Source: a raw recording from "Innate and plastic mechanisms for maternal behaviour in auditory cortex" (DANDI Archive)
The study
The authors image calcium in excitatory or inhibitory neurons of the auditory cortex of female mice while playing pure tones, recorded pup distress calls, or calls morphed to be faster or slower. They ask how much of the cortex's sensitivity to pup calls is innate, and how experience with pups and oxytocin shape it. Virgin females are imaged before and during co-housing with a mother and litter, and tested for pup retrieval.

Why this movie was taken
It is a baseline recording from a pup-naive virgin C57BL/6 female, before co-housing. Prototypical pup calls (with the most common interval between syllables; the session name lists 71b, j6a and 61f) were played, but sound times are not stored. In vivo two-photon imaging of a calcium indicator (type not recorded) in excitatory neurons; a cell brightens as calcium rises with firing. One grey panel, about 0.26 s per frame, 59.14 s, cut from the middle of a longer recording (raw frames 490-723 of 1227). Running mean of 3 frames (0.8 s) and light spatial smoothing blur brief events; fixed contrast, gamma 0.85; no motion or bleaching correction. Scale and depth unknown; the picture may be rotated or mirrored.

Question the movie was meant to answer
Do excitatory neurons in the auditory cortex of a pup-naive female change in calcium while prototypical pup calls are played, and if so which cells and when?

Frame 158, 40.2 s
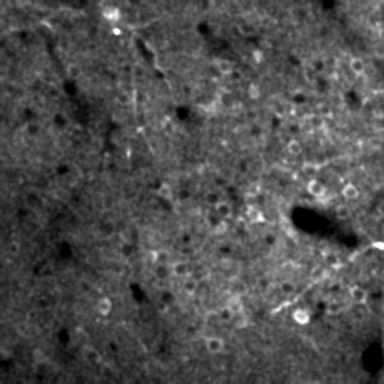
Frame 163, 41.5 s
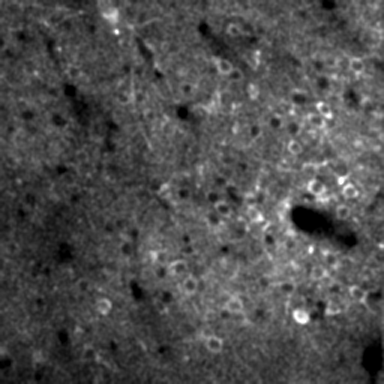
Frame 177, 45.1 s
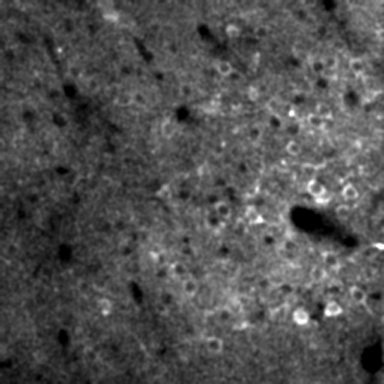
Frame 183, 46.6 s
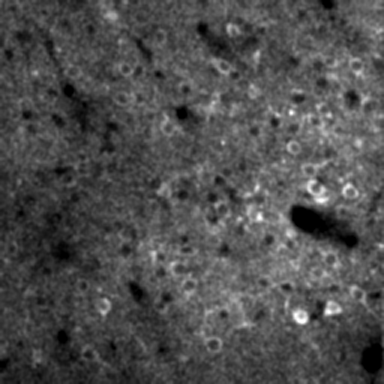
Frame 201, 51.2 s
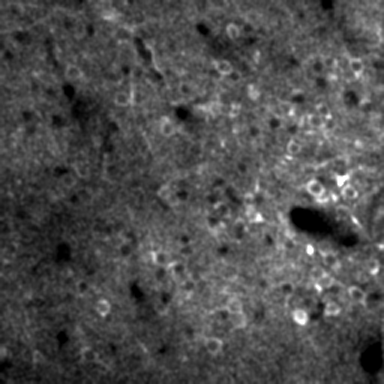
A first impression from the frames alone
The vessel-flanking assembly has a small version (pair only) and a large version (many sites). At 41.5 s the pair is lit but the flank streak and the spot above the persistent body are not evident. At 51.2 s the pair and those extra sites are all bright, and by 52.2 s the pair again outlasts them. If this is one tree, events may differ in how much of the tree they recruit, for example a modest somatic burst versus a widespread dendritic calcium spike. If these are several cells, the pair forms a core that extra input expands. The notes stress synchrony but not the graded membership. A weaker event whose outer sites stay below visibility is the simplest alternative.

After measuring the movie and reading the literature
The "pair-only" event also lights the outer spots
Spots around a blood vessel in a mouse's auditory cortex, probably parts of one nerve cell, brighten together in all seven detected events, and the event that seemed to light only two of them also lit the others weakly, although whether events come in two sizes or a smooth range cannot be told.

The first reader proposed two versions of an event around a large vessel: a small one lighting only a pair, and a large one recruiting a streak and more spots.

Three needed tests cannot be run: tracing the connections in a stack, measuring unclipped amplitudes over the full recording, and relating events to calls. A fourth, whether event sizes form one range or two, was run and leans towards two.

The main correction is that the small event is not pair-only. At frame 163 three of four outer sites exceed the 99th percentile of 300 control sites, and their mean (306) exceeds all 3000 random four-site groups (maximum 151). When events are detected from the pair alone, 7 of 7 in two recordings show this, narrowly at frame 215; all four sites pass singly in 4 of 7. By eye the weak rise hardly clears the mottled background, while the pair clips the display. Allowing for clipping, the spot is about half as bright in the small event.

The same six sites, and no others, appear in correlation maps made separately in the main movie and in rec_15980846, with processes leaving the triangular body. Outer sites are not clearly active without the pair. One neuron cut by the imaging plane is the best reading; its tree and cell type are inferred. The claim covers one cell in one mouse.

Results against a simple account matter. The five smaller events (outer 156-367) are separate from the two large ones (1178, 1360); the two-group model has lower BIC; rank correlation with the spot is only 0.57 (p=0.18) and vanishes without the two largest. The outer/spot ratio is higher in the large events than in most small ones, though two small events share it. The body sometimes rises with little spot signal. I therefore withdraw a smooth graded series: strength classes remain possible, pair-only membership does not.

Processing could contribute. The 3-frame mean and smoothing dilute brief thin signals, clipping flattens the pair, and the clip edge truncates the first events. These can create the pair-only look and distort ratios, but not the same six co-active sites in two recordings. Movement of about 2 pixels accompanies the 51 s onset, yet almost none the 41.5 s onset.

The record does not mention dendrites; the paper could not be opened. The nearest opened paper, PMC6974354, reports largely shared soma-dendrite events, amplitude-dependent fading and slower somatic signals in layer 5 of visual cortex. What is left as new is one more example in auditory cortex.

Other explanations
1. Two modes in the same neuron, for example a somatic burst and a widespread dendritic calcium spike (about 20%). For: outer amplitudes of the 7 events split into five of 156-367 and two of 1178-1360, two-group BIC is lower, and outer/spot is higher in the two large ones. Against: even the smaller class includes outer sites; two small events share the large ratio; frame 1 has intermediate values (spot 2622, outer 584), though it is cut by the clip edge. With two large events this cannot be decided.
2. Several cells with a core pair (about 8%). For: no stack, and the body can rise with little spot signal. Against: same membership in two recordings, outer sites never clearly without the pair, and visible processes from the body.
3. Movement or refocusing as the cause (about 3%). For: the 51 s event begins with about 2 px of movement in x. Against: almost none at the 41.5 s onset, and only a slight wobble at the second movie's large event. It may still alter the 51 s amplitudes.
4. Noise or chance (under 2%). Against: random-site and shift controls.

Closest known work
PMC6974354 (passages opened), layer 5 neurons of awake mouse V1. Same: dendritic events are mostly shared across branches and with the soma; about 40% of somatic events attenuate toward the tuft with amplitude and distance; somatic kinetics are slower; apparently compartment-specific events are mostly small and checked against threshold. Differs: visual cortex, identified layer 5 tufts, two planes; here one unidentified cell in auditory cortex, one plane. Left as new: only a further example in another area.
PMC13475495 (abstract only): two types of regenerative dendritic event in hippocampal CA3, one large and global; relevant to the two-mode rival.
PMC9233502 (abstract only): tuft and basal dendrites of layer 2/3 neurons in mouse auditory cortex; about learning.

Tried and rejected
Claim of a smooth graded series: withdrawn. It rested on 11 events that I picked by hand; pair-only detection gives 7, with no significant rank correlation and a lean towards two groups.
Earlier circular-shift p-values allowed an identity shift; redone in a check.
Rim pixels as an unclipped pair measure: too weak in small events and selected from the large one.
Leaky linear model: fits the large events (0.90-1.00) but the spot is 1.5-3.5 fold above prediction in five smaller ones, while E2 and o12 fit; evidence against simple scaling, not decisive.
The spot's small event is nearly flat for three frames and then gone (989, 1108, 991, 119), as one bright raw frame under the running mean would give; unusually brief for a calcium signal and unexplained, with no movement at onset.
The clipping-aware fit shows a brief spot rise near main frame 151 that is modest in the direct trace (235).
Full 1227-frame traces and call timing: not available.

